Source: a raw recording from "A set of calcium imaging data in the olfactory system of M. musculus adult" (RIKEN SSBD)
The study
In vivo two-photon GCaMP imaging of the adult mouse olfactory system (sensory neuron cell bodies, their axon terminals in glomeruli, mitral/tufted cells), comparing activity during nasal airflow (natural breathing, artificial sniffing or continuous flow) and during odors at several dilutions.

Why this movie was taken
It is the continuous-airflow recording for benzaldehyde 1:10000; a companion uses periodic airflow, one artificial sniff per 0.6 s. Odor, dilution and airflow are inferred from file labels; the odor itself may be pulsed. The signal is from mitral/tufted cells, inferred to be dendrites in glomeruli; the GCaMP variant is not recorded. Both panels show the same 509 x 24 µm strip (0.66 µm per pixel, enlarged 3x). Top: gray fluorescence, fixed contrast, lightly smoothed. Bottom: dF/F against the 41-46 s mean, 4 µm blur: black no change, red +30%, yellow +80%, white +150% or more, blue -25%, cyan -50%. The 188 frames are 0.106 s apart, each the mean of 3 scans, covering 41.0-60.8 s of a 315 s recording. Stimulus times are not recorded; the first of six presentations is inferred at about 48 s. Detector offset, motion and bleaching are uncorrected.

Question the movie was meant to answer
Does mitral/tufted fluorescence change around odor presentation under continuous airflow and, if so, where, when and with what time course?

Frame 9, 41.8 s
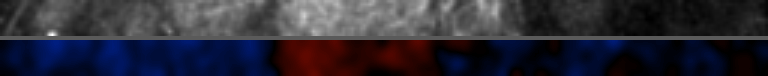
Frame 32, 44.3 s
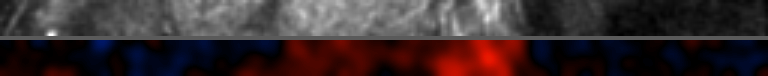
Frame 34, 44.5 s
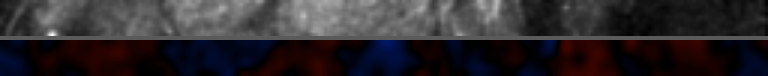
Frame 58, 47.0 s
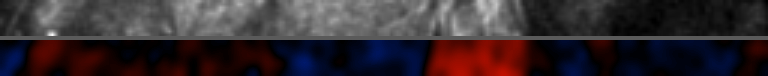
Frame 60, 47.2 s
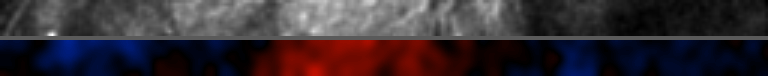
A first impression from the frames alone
Spontaneous activity often has the odor pattern's signs, or their reverse, outside the response. Seen: at 46.1 and 47.0 s the glomeruli opposite the dim tissue and those beside the dim end are raised while the central one is low, the same signs as at 48.8 s but far weaker and without the dim tissue. The reverse appears at 45.4, 51.7 and 55.6 s. Central and opposite-end groups also have opposite signs at 41.8, 47.2, 52.9 and 57.3 s. The display subtracts no field mean, so opposition is not imposed. Exceptions exist: both rise at 42.7 and 59.0 s and both are low at 48.3 and 60.8 s. Inference: standing push-pull connections, or shared airflow-related input of different sign or phase, may shape activity before odor. The notes call the fluctuations mostly independent; the displayed frames are a selected subset, so the link may be weaker than it looks.

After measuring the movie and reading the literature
One glomerulus weakly opposes others without odor
In one recording under steady airflow, the glomerulus that odor slightly suppresses also tended weakly to dim when three other regions brightened outside the odor response, but this was not detected in the one companion recording with pulsed airflow and its cause is untested.

Two limits come first. The one companion movie does not show this effect (0 of 1), and the test the reader proposed, on the whole 315 s recording, cannot be run because only about 20 s is available.

In this strip of mouse olfactory bulb, benzaldehyde brightens the glomeruli at the left (L), those beside the dim end (R) and the dim tissue (D), and slightly suppresses a large central glomerulus (C). The reader saw the same signs, or their reverse, in odor-free frames.

The quoted frames are genuine. At 47.0 s L, C and R are +8, -7 and +30%; at 55.6 s they are -10, +23 and -9%. Exceptions, such as 42.7 s, are equally genuine.

Over all 158 odor-free frames the tendency is weak. C correlates at -0.23 with L, -0.25 with D and -0.16 with R, the last not significant; L2 is null. As a group L, R and D average -0.215 (p about 0.0003), negative in 2 of 2 segments and 8 of 9 two-second blocks. Of the eight possible sign patterns, the odor's carries most variance, which supports the reader's title. Yet it explains only a few percent of variance, the three-region pattern is no commoner than chance, and L and R oppose C together in 30% of frames against 25% expected. L and R are not reliably coupled, and D, left out by the reader, takes part.

The data handling is an unlikely source. Three-scan averaging and smoothing act locally and cannot create opposition between distant glomeruli. Choosing display frames did exaggerate it; all frames were used here. The excerpt is short, so chance remains possible. Lateral motion is subpixel and regressing it out changes little; detector undershoot does not fit. Depth motion and blood-related signals are untested.

In the companion, one air pulse per 0.6 s makes all regions brighten together. With that cycle removed no opposition is detected (-0.01, p 0.44; simulated power 0.98). A fixed push-pull circuit independent of airflow is therefore not supported.

What is seen is opposition of one glomerulus to three regions in one recording. Its cause is untested. Weak broad inhibition or competition is my best guess (about 40%, inference), but C and L show no significant lead or lag, so shared slow input of opposite sign is nearly as plausible. The nearest paper I opened, PMC6367436, shows weak widespread inhibition of baseline firing by stimulation. What would be new is opposition without odor; ten searches did not find it, and the source paper could not be read. It is a modest lead.

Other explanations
(1) Shared slow input (airflow, brain state, breathing) reaching C with opposite sign. For: broad, grows on smoothing (-0.37), seen in one airflow regime only; no lead or lag. Against: under pulsed airflow C moves with the same sign as all others; no breathing trace to test it. About 0.3.
(2) Chance, with 16.7 s of data and a hypothesis formed on the same frames. For: single-pair p 0.01-0.02, family-wise 0.04, no replicate. Against: group test p about 0.0003 with two surrogate types, 2 of 2 segments, 8 of 9 blocks, best of 8 sign patterns. About 0.15.
(3) Artefact. Motion is subpixel (sd 0.15-0.20 display px; injected 1 px shifts recovered) and regressing it out leaves C-L -0.22, C-R -0.14, C-D -0.30. Laser fluctuation would correlate positively. Detector undershoot would give equal absolute falls, but slopes on C run from -0.012 to -0.123 and L2 did not fall (+0.012) when the line mean rose 0.106 at odor; however the left edge did fall (-0.017). No saturation in C. Hemodynamic or out-of-focus change, and motion in depth, cannot be excluded. About 0.1.
(4) Fixed specific push-pull wiring that reproduces the odor map. For: the odor sign pattern is the best of 8. Against: L and R uncorrelated; not detected in the periodic residual. About 0.05.

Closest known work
Nearest: PMC6367436 (opened in passages): optogenetic mapping shows sparse strong lateral inhibition (about 5% of spots) plus weak inhibition from many glomeruli lowering M/T baseline firing. Same: weak broad inhibition of baseline. Differs: evoked, single units. Left as new, if it repeats: odor-free opposition of one glomerulus to several others, with the odor's signs, in steady but not pulsed flow.
PMC11908152 (opened in passages): awake M/T glomeruli are suppressed in proportion to others' odor excitation; odor-evoked only.
PMC13116878 (opened in passages): glomerulus-specific basal activity, partly airflow-driven, with ongoing calcium fluctuations; no opposition reported in the passages read.
PMC3610170 (opened in passages): clean-air sniff bursts move the whole field, like the periodic companion.
PMC3027679 (opened in passages): rat, odorless flow shapes M/T firing; continuous flow gives no slow LFP rhythm.
PMC3166066 (opened in passages): spontaneous bulb units under nerve block.

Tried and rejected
L leading C withdrawn: p 0.21. Event averages: at 11 upward C events L +0.01, R 0.00, D -0.07 (L opposite in 45%, R 64%, D 100%); at 9 downward events L +0.04, R +0.05, D +0.01 (67%, 56%, 56%): weak and asymmetric. Frame-by-frame C-versus-R sign opposition was 0.50 before odor and 0.60 after, and C-versus-L 0.66 before (p 0.017) and 0.51 after: not stable across segments. A check's motion estimate failed in the companion movie and was replaced. Checks stopped on code errors. Detector undershoot and lateral motion rejected. Not runnable: the whole 315 s, a second continuous-flow movie, breathing regression. PMC5011451 could not be opened.

